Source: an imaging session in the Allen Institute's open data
# Deep visual cortex answers a picture twice, and turns down when the mouse stops to drink

About 375 micrometres down in one mouse's primary visual cortex, a familiar picture drives two small sets of excitatory neurons. One responds when the picture appears. The other responds in the grey interval after it vanishes, and is also particular about which picture it was. As the picture keeps repeating, the first set weakens and the second strengthens. The first set still carries a trace of the encounter minutes later.

These slow changes were visible because the mouse was impatient. She licked too early so often that the task kept postponing its next picture, sometimes for a minute and a half. By the usual score she performed at chance. Yet her cortex signalled the changes she missed as strongly as those she caught, and on most misses she was simply late. That accident allows a comparison of trials with and without water. Visual responses were less than half as large when she started to drink, and standing still explains only part of the loss.

## The circuit and the experiment

Primary visual cortex receives the eye's signals through the thalamus and reshapes them with local excitation and inhibition. The depth imaged here is near the border between layer 4, the main input layer, and layer 5, a main output layer. The layer was not confirmed anatomically. Excitatory neurons made the calcium indicator GCaMP6f, which brightens when a cell fires, and 198 of them were followed at 31 frames per second.

The mouse, a five-month-old female, ran on a disc with her head fixed. For an hour, one of eight natural pictures flashed for 250 milliseconds, followed by 500 milliseconds of grey, over and over. When the picture changed, a lick 150 to 750 milliseconds later earned water. Early licks postponed the change. She had seen these pictures in 13 earlier sessions. This session held 135 changes and 137 omitted flashes, and ended with ten showings of a short film.

Response sizes below are percentage rises in fluorescence, after removing the glow of the surrounding axons and dendrites. All measurements come from this one session. Other work is cited by name, and the mechanisms are interpretations.

## 1. Each picture has a small, stable set of cells

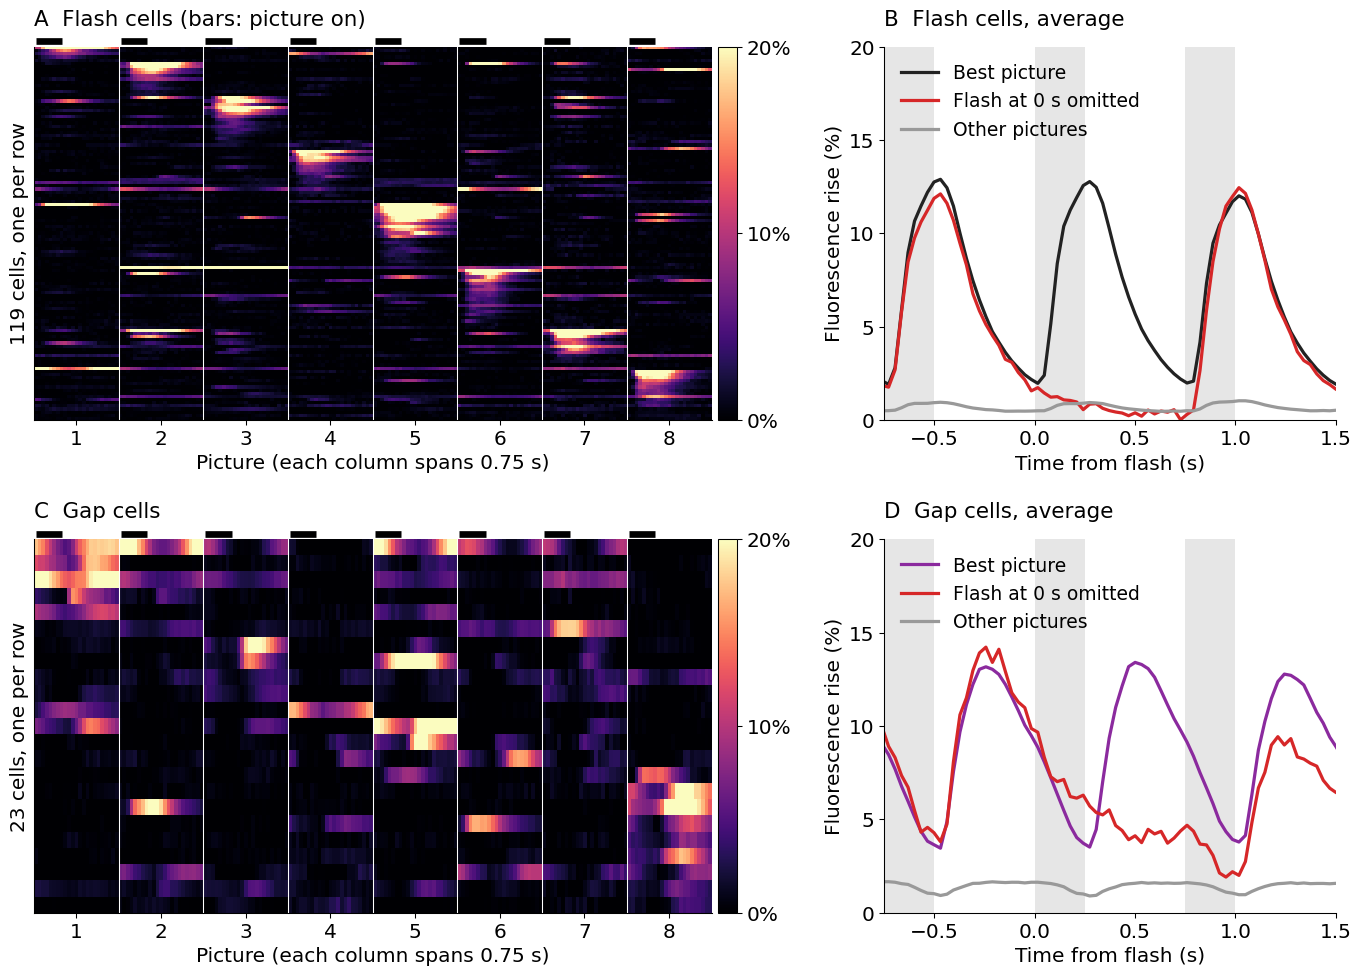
*Left: cells sorted using half of the data and displayed using the other half. Right: average responses, with grey bands at the scheduled flashes.*

Of the 198 neurons, 119 brightened reliably, by at least 3%, when some picture appeared. I call them flash cells. Their responses began 60 to 100 milliseconds after picture onset, and no cell met the same standard at random times. They were highly selective: 67 answered only one picture and another 31 only two. Each picture recruited 15 to 32 cells, which was enough to identify it on 99.7% of held-out repeats.

Preferences barely moved. Eighty-five flash cells responded to repeats, while the rest met the standard only at changes. Of those 85, 79 had the same favourite in both halves of the hour, close to the 81 that agreed between interleaved samples. Only six changed their response size more than twofold. The pattern from the first 20 minutes identified 99.6% of flashes in the last 20, although the pupil widened by 16% over the task.

Many quiet cells were capable of far more. The film drove peaks above 10% in 38 of the 65 cells with no picture response, about the same share as among the rest (73 of 133). A cell's strength for pictures did not predict its strength for the film (rank correlation 0.06). The likely explanation is that each neuron needs a particular visual pattern to cross threshold, and eight still pictures supply few such patterns.

## 2. Gap cells report the picture that has just gone

Twenty-three neurons, 12% of the population, brightened after a picture disappeared. These gap cells typically peaked 280 milliseconds into the grey interval. The screen was the same after every picture, but their activity was not. In held-out data they rose by about 8% after their best picture and by under 1% after the others. Twelve responded after just one picture. Together they identified the preceding picture 77% of the time, or 69% with leftover calcium from the flash discounted, against about one in eight by chance.

The rise is fresh activity, because leftover calcium could only decay. It also belongs to a different set of cells. Nine gap cells were flash cells too, but nearly always for another picture. Of 39 pairings of cell and picture that gave a gap response, only two also gave a flash response.

The gap cells could have been anticipating the next flash, but omissions argue against that. When a flash was left out, their average signal drifted down by 1.6% instead of climbing by 8.3%. Most needed a real picture to end. Three instead stayed bright through the omission and dimmed when the picture returned, as though each flash held them down.

Gap cells also account for most of the apparent suppression in this population. Nineteen cells dimmed reliably during repeated flashes, and 12 of those were gap cells, in most of which dimming may be just the decay of the last gap response. Only five cells in the whole population climbed reliably through an omission, two of them strongly. Ramping of that kind is prominent in VIP inhibitory neurons in this task and rare in upper-layer excitatory cells (Garrett and colleagues, 2020, eLife). It was rare at this depth as well.

The simplest mechanism is a response to reversed contrast. When a bright patch returns to grey, that part of the screen darkens, so a picture's disappearance resembles the arrival of its negative. Rebound from picture-specific inhibition would look similar, and calcium signals cannot separate the two.

## 3. Repetition weakens flash cells and strengthens gap cells

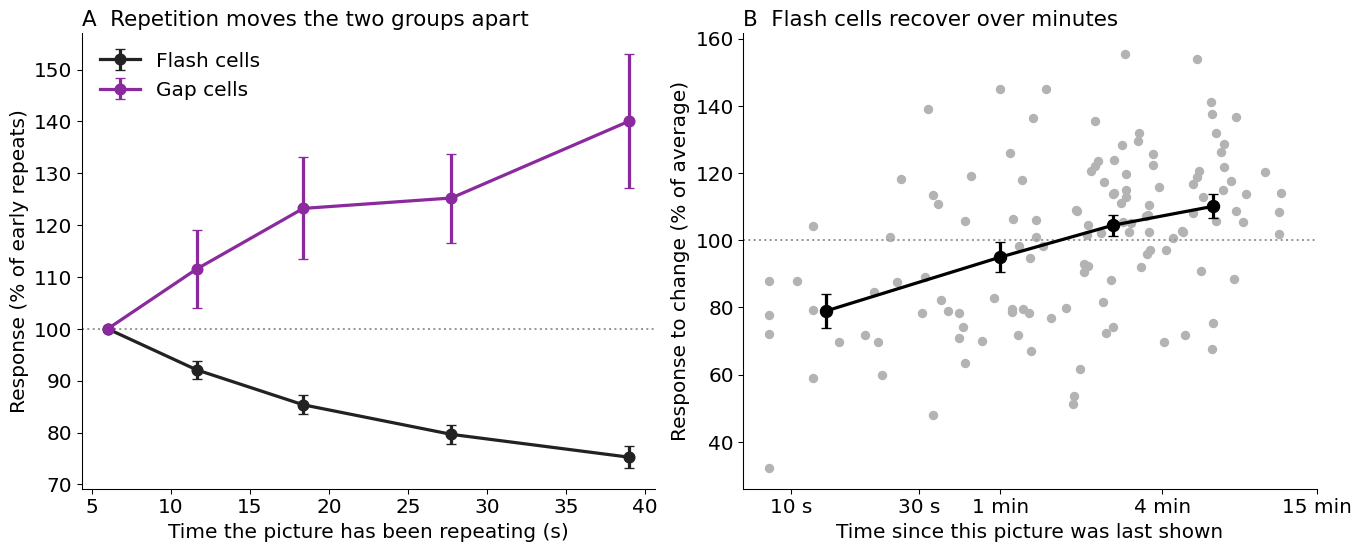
*Left: responses during long runs of one picture. Right: each grey dot is one change, scaled to the average for that picture. Bars are standard errors.*

A picture typically stayed for 18 seconds, and the longest run lasted 94. In 57 long runs, responses 4 to 8 seconds in could be compared with those 22 to 44 seconds in. Flash responses fell by 21% (95% confidence interval 18 to 25%), and 90 of the 119 cells declined. Gap responses grew by 29% (12 to 49%), and 18 of the 23 cells increased.

A general loss of alertness or a fading indicator should lower both groups. Speed and pupil size changed little within runs. When only periods of steady running counted, flash responses still fell by 23% and gap responses still rose by a quarter to a third.

Gap cells also seemed to build up quickly, since their first response to a new picture was only about a third of its later size. That impression is misleading. The mouse nearly always braked at that moment, and gap cells were just as weak when she braked during an ordinary repeat. Only the slow growth can be credited to repetition.

Mouse visual cortex is known to contain both depressing and sensitizing excitatory cells, with the balance set by different inhibitory neurons (Heintz and colleagues, 2022, Nature Communications). Here the direction of change went with the moment at which a cell responded. My guess is that a single process produces both. As the pathways carrying a picture adapt, they drive flash cells less and restrain the opposing cells less, leaving something like a growing negative afterimage.

## 4. Flash cells remember a picture for minutes

The adaptation outlasted the run that caused it. When a picture returned within 30 seconds, its cells gave 79% of their average response to a change. They gave 95% after 30 to 90 seconds away, 104% after 90 seconds to four minutes, and 110% after longer absences.

Across 128 returns, the rank correlation between time away and response was 0.46, higher than in any of 2,000 shuffles. It was positive for all eight pictures and was still present among absences longer than 90 seconds (0.28). It survived allowance for speed, pupil size, brain movement, time in the session, trial outcome and the preceding picture. Cells that did not respond to the returning picture showed little or no such trend.

So these neurons register how recently a picture was seen, even after many days of familiarity and with other pictures shown in between. A brief rest did little by comparison. One omitted flash raised the next response by only about 8% once leftover calcium was allowed for, a borderline effect.

Simple fatigue of the whole neuron fits poorly. In cells that responded to two pictures, a run of one did not weaken the response to the other. That response was instead 1.2 to 1.5 times larger than after an ineffective picture, depending on the measure, although leftover calcium may exaggerate the increase. The memory therefore probably lies in the particular inputs a picture uses, or in inhibition matched to them. Stimulus-specific repetition effects lasting minutes have also been found in monkey primary visual cortex (Peter and colleagues, 2021, Cell Reports).

## 5. The cortex signals missed changes in full

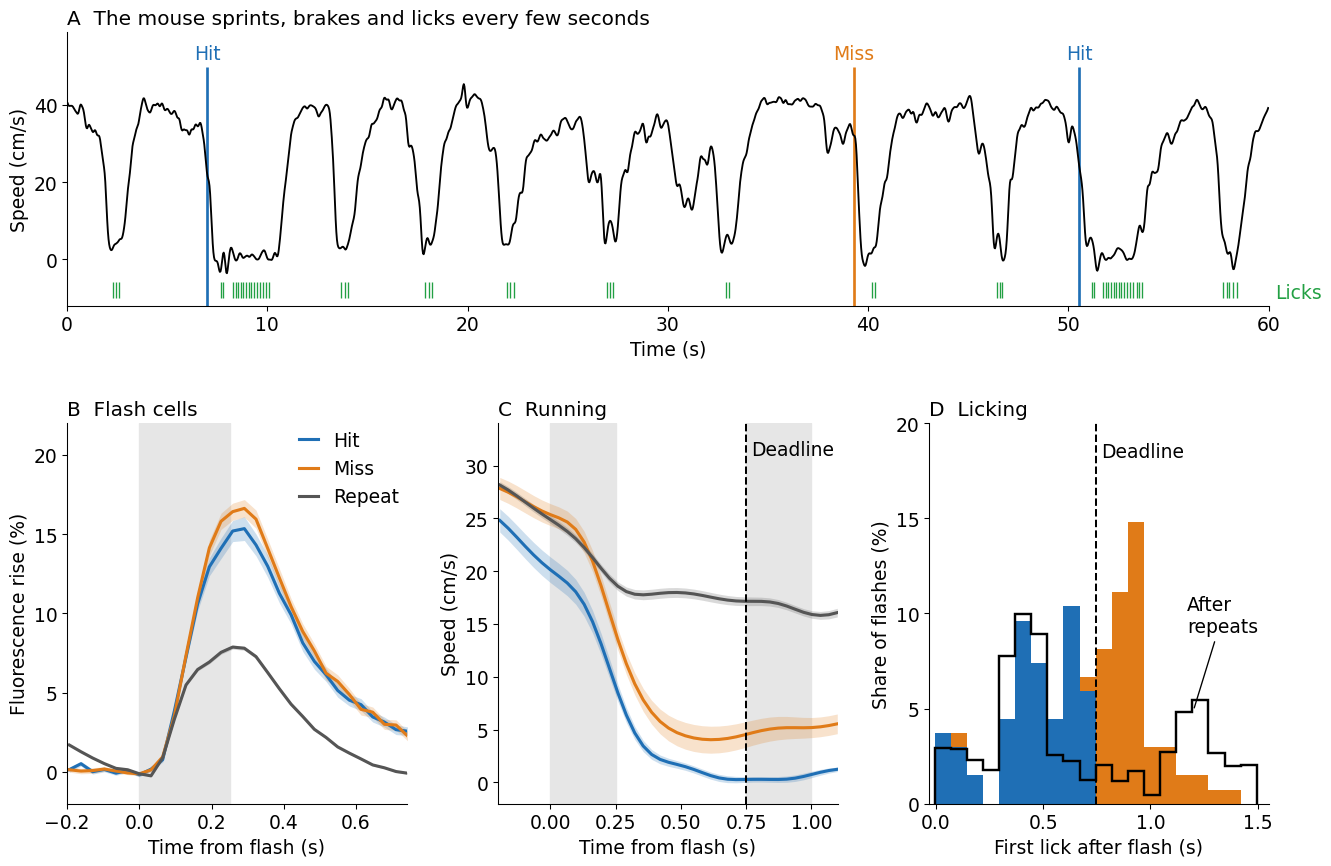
*Top: one minute of behaviour. Bottom: cortical response, running speed and first lick after a change. Hits are blue and misses orange. Dark lines show repeats that came at the same point in her licking cycle.*

Flash cells brightened 1.7 times as much for a change as for a repeat, and some estimates of their firing put the ratio higher. A larger response to change is the standard result in this task, and adaptation has been proposed as the memory that makes changes stand out (Hu and colleagues, 2021, PLoS Computational Biology). Cells varied widely: about a quarter kept less than a third of their change response during repeats, while a similar number kept more than four fifths.

The responses to change and repeat rose together until about 100 milliseconds after picture onset. Then the repeat response levelled off while the change response kept climbing. This hints that repetition removes later amplification or recruits delayed inhibition. The first volley of input may weaken too, since the surrounding axons and dendrites responded about twice as strongly to a change from the start.

The mouse's score suggests that she made no use of this signal. She caught 68 of 135 changes (50%) and licked on 11 of 20 sham changes (55%), in which the picture stayed the same. All hour she cycled through sprinting, braking and licking, typically once every 4.7 seconds.

Her neurons did not share the failures. The change response was 1.8 times a typical repeat on misses and 1.6 times on hits. The lower value for hits came mostly from trials with early licks, when she was probably already stopping. Population activity separated changes from repeats equally well on both kinds of trial, scoring 0.94 on misses and 0.93 on hits, where 0.5 is chance and 1 is perfect. Nor did flash cells give any extra response to repeats that drew a false lick.

Her running shows that she noticed the changes. Extra braking began about 180 milliseconds after a change. She was nearly still for the last 400 milliseconds before the deadline after 87% of changes, against 20% of repeats at the same point in her licking cycle. On 54 of the 67 misses she licked within 1.1 seconds, compared with 13% of such repeats that had drawn no lick by the deadline. The median lick on misses came at 0.91 seconds.

Most misses therefore appear to arise after visual cortex has signalled the change, and braking was not the bottleneck. On 52 of the 67 she had stopped within half a second. She then typically stood for another half second before licking, whereas in her habitual stops the lick followed within about a tenth of a second.

She caught 65% of changes that arrived when she was running below 20 centimetres per second, and 37% of those above 30. But she also licked after 85% and 15% of repeats at those speeds, so slow running mainly marked a lick that was already coming. My guess is that a change halted her at once, but drew a prompt lick only if one was already prepared.

## 6. Stopping and drinking turn both groups down

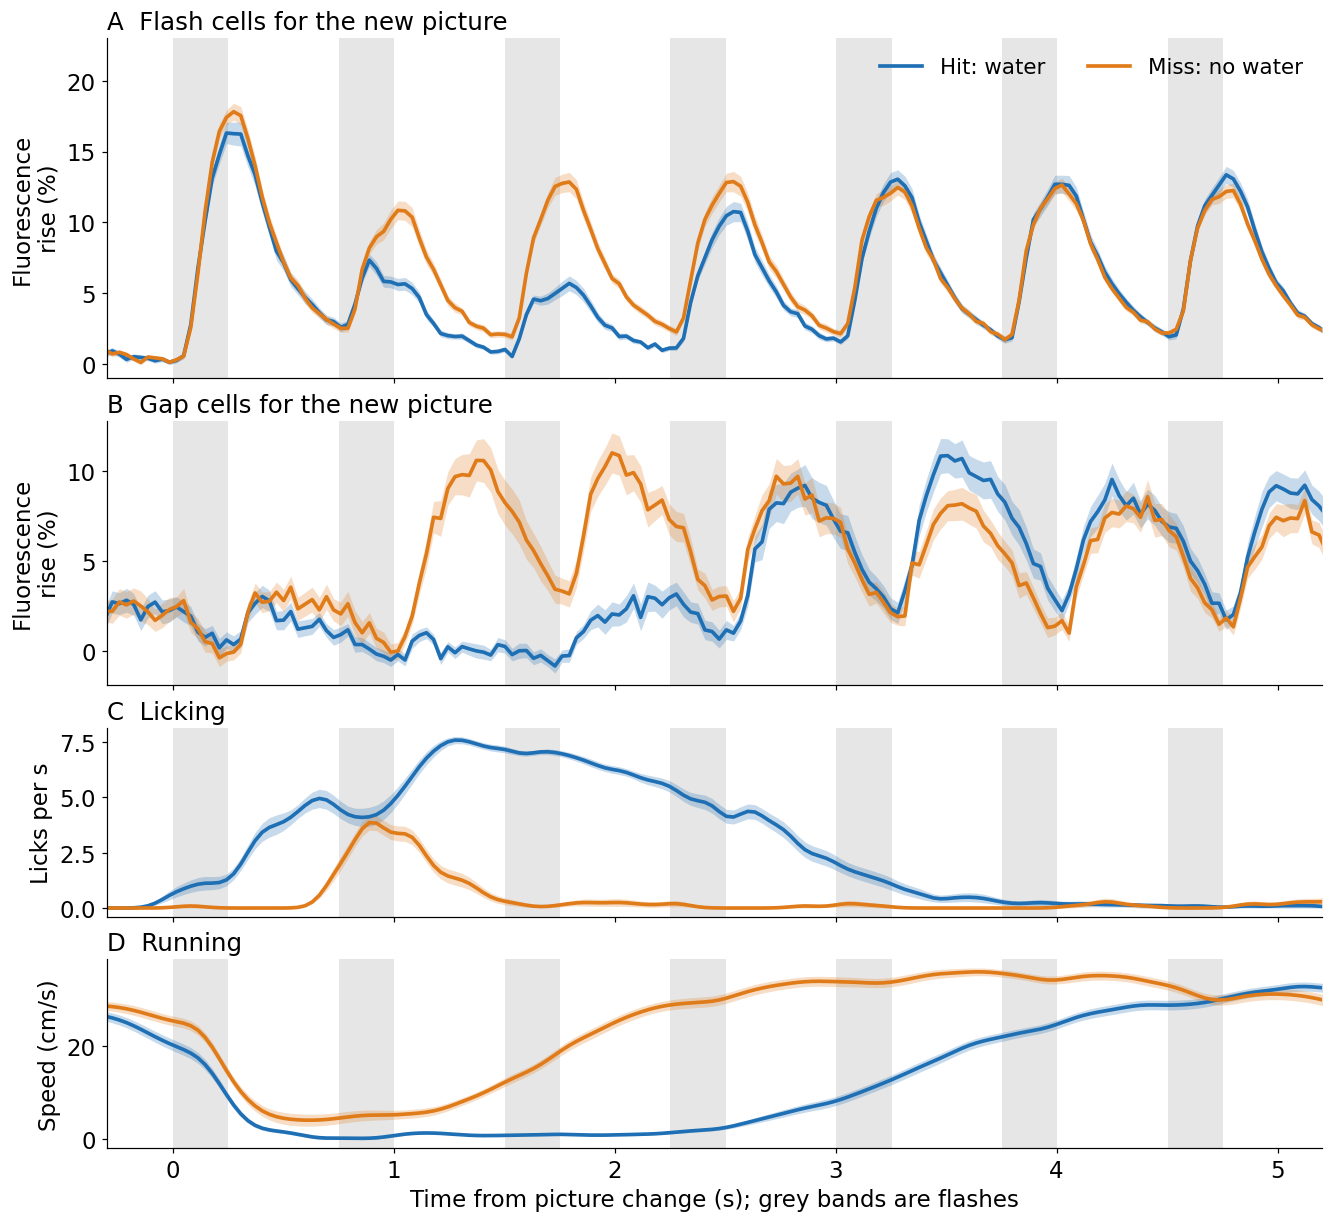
*Activity and behaviour after a change. The first response is similar with and without water, and the next two differ sharply.*

On the two flashes after a rewarded change, flash cells gave only 45% of the response they gave after a miss (confidence interval 39 to 52%). The loss was nearly universal, affecting 113 of the 119 cells. Gap cells fell to 23%, and all 23 were affected. No cell showed a substantial increase with water. The population still identified the picture on 87% of these flashes, compared with 98% after misses.

The difference held for licks that landed just either side of the deadline, on 26 hits and 32 misses. The responses to the change itself were alike, at 1.77 and 1.85 times a typical repeat. Two flashes later they were 0.48 with water and 1.27 without. By then she was licking in place after hits, but running again at about 19 centimetres per second after misses. Much of what looks like rapid adaptation after a change in this mouse therefore depends on what she did next.

Running is known to alter visual responses through several kinds of inhibitory neuron (Dipoppa and colleagues, 2018, Neuron). Here flash responses hardly varied between 10 and 40 centimetres per second, but were about a third smaller during her brief, unrewarded stops. Stillness explains only part of the dip with water. On the first repeat after a change, with the mouse stationary either way, responses were 0.39 of typical with water and 0.64 without. By the third repeat they were back to 0.96 on trials where she was still standing and, for the most part, still licking.

Without water, the dip was deepest just as she stopped. Flashes that arrived in the quarter second before an unrewarded bout of licking evoked 48% of the usual response. Gap responses dropped to about a quarter when she braked during repeats. Each stop thus brought a brief dip, and drinking deepened and prolonged it, whether through the water itself or the sustained licking.

The brain shifts when a mouse brakes, so some of the brief dip could be optical. Movement is a poor explanation for the effect of drinking, although shifts in depth were not measured. Sideways displacement was similar after hits and misses, and the resting brightness of unresponsive cells fell by less than 3% during drinking. The eye stayed open, gaze was nearly the same on the two affected flashes, and the pupil was then at most about 4% narrower.

During drinking, flash responses started at about 80% of their strength after misses and had fallen to 40% by the end of the flash. My guess is that input still arrives, while the cortex briefly loses the amplification that sustains it. A pause in neuromodulatory drive, or a rise in local inhibition as the animal turns from watching to consuming, could do this. Neither was recorded.

## What this adds up to

In this patch of cortex, the picture determines which cells respond, and that assignment holds for the whole hour. How strongly they respond depends on the last few minutes of viewing and the last second or two of action. Recent exposure shifts activity from the cells that mark a picture's arrival toward those that mark its departure, while stopping to drink lowers both.

The proportions deserve more caution than the directions. Only cells active enough to be detected were counted, and the counts depend on the 3% threshold and on how much surrounding glow is removed. Up to 26 flash cells lay so close to a stronger cell with the same preference that they may partly echo it. The gap cells are a small sample, and one unusually impulsive mouse cannot show whether these effects are special to this depth.

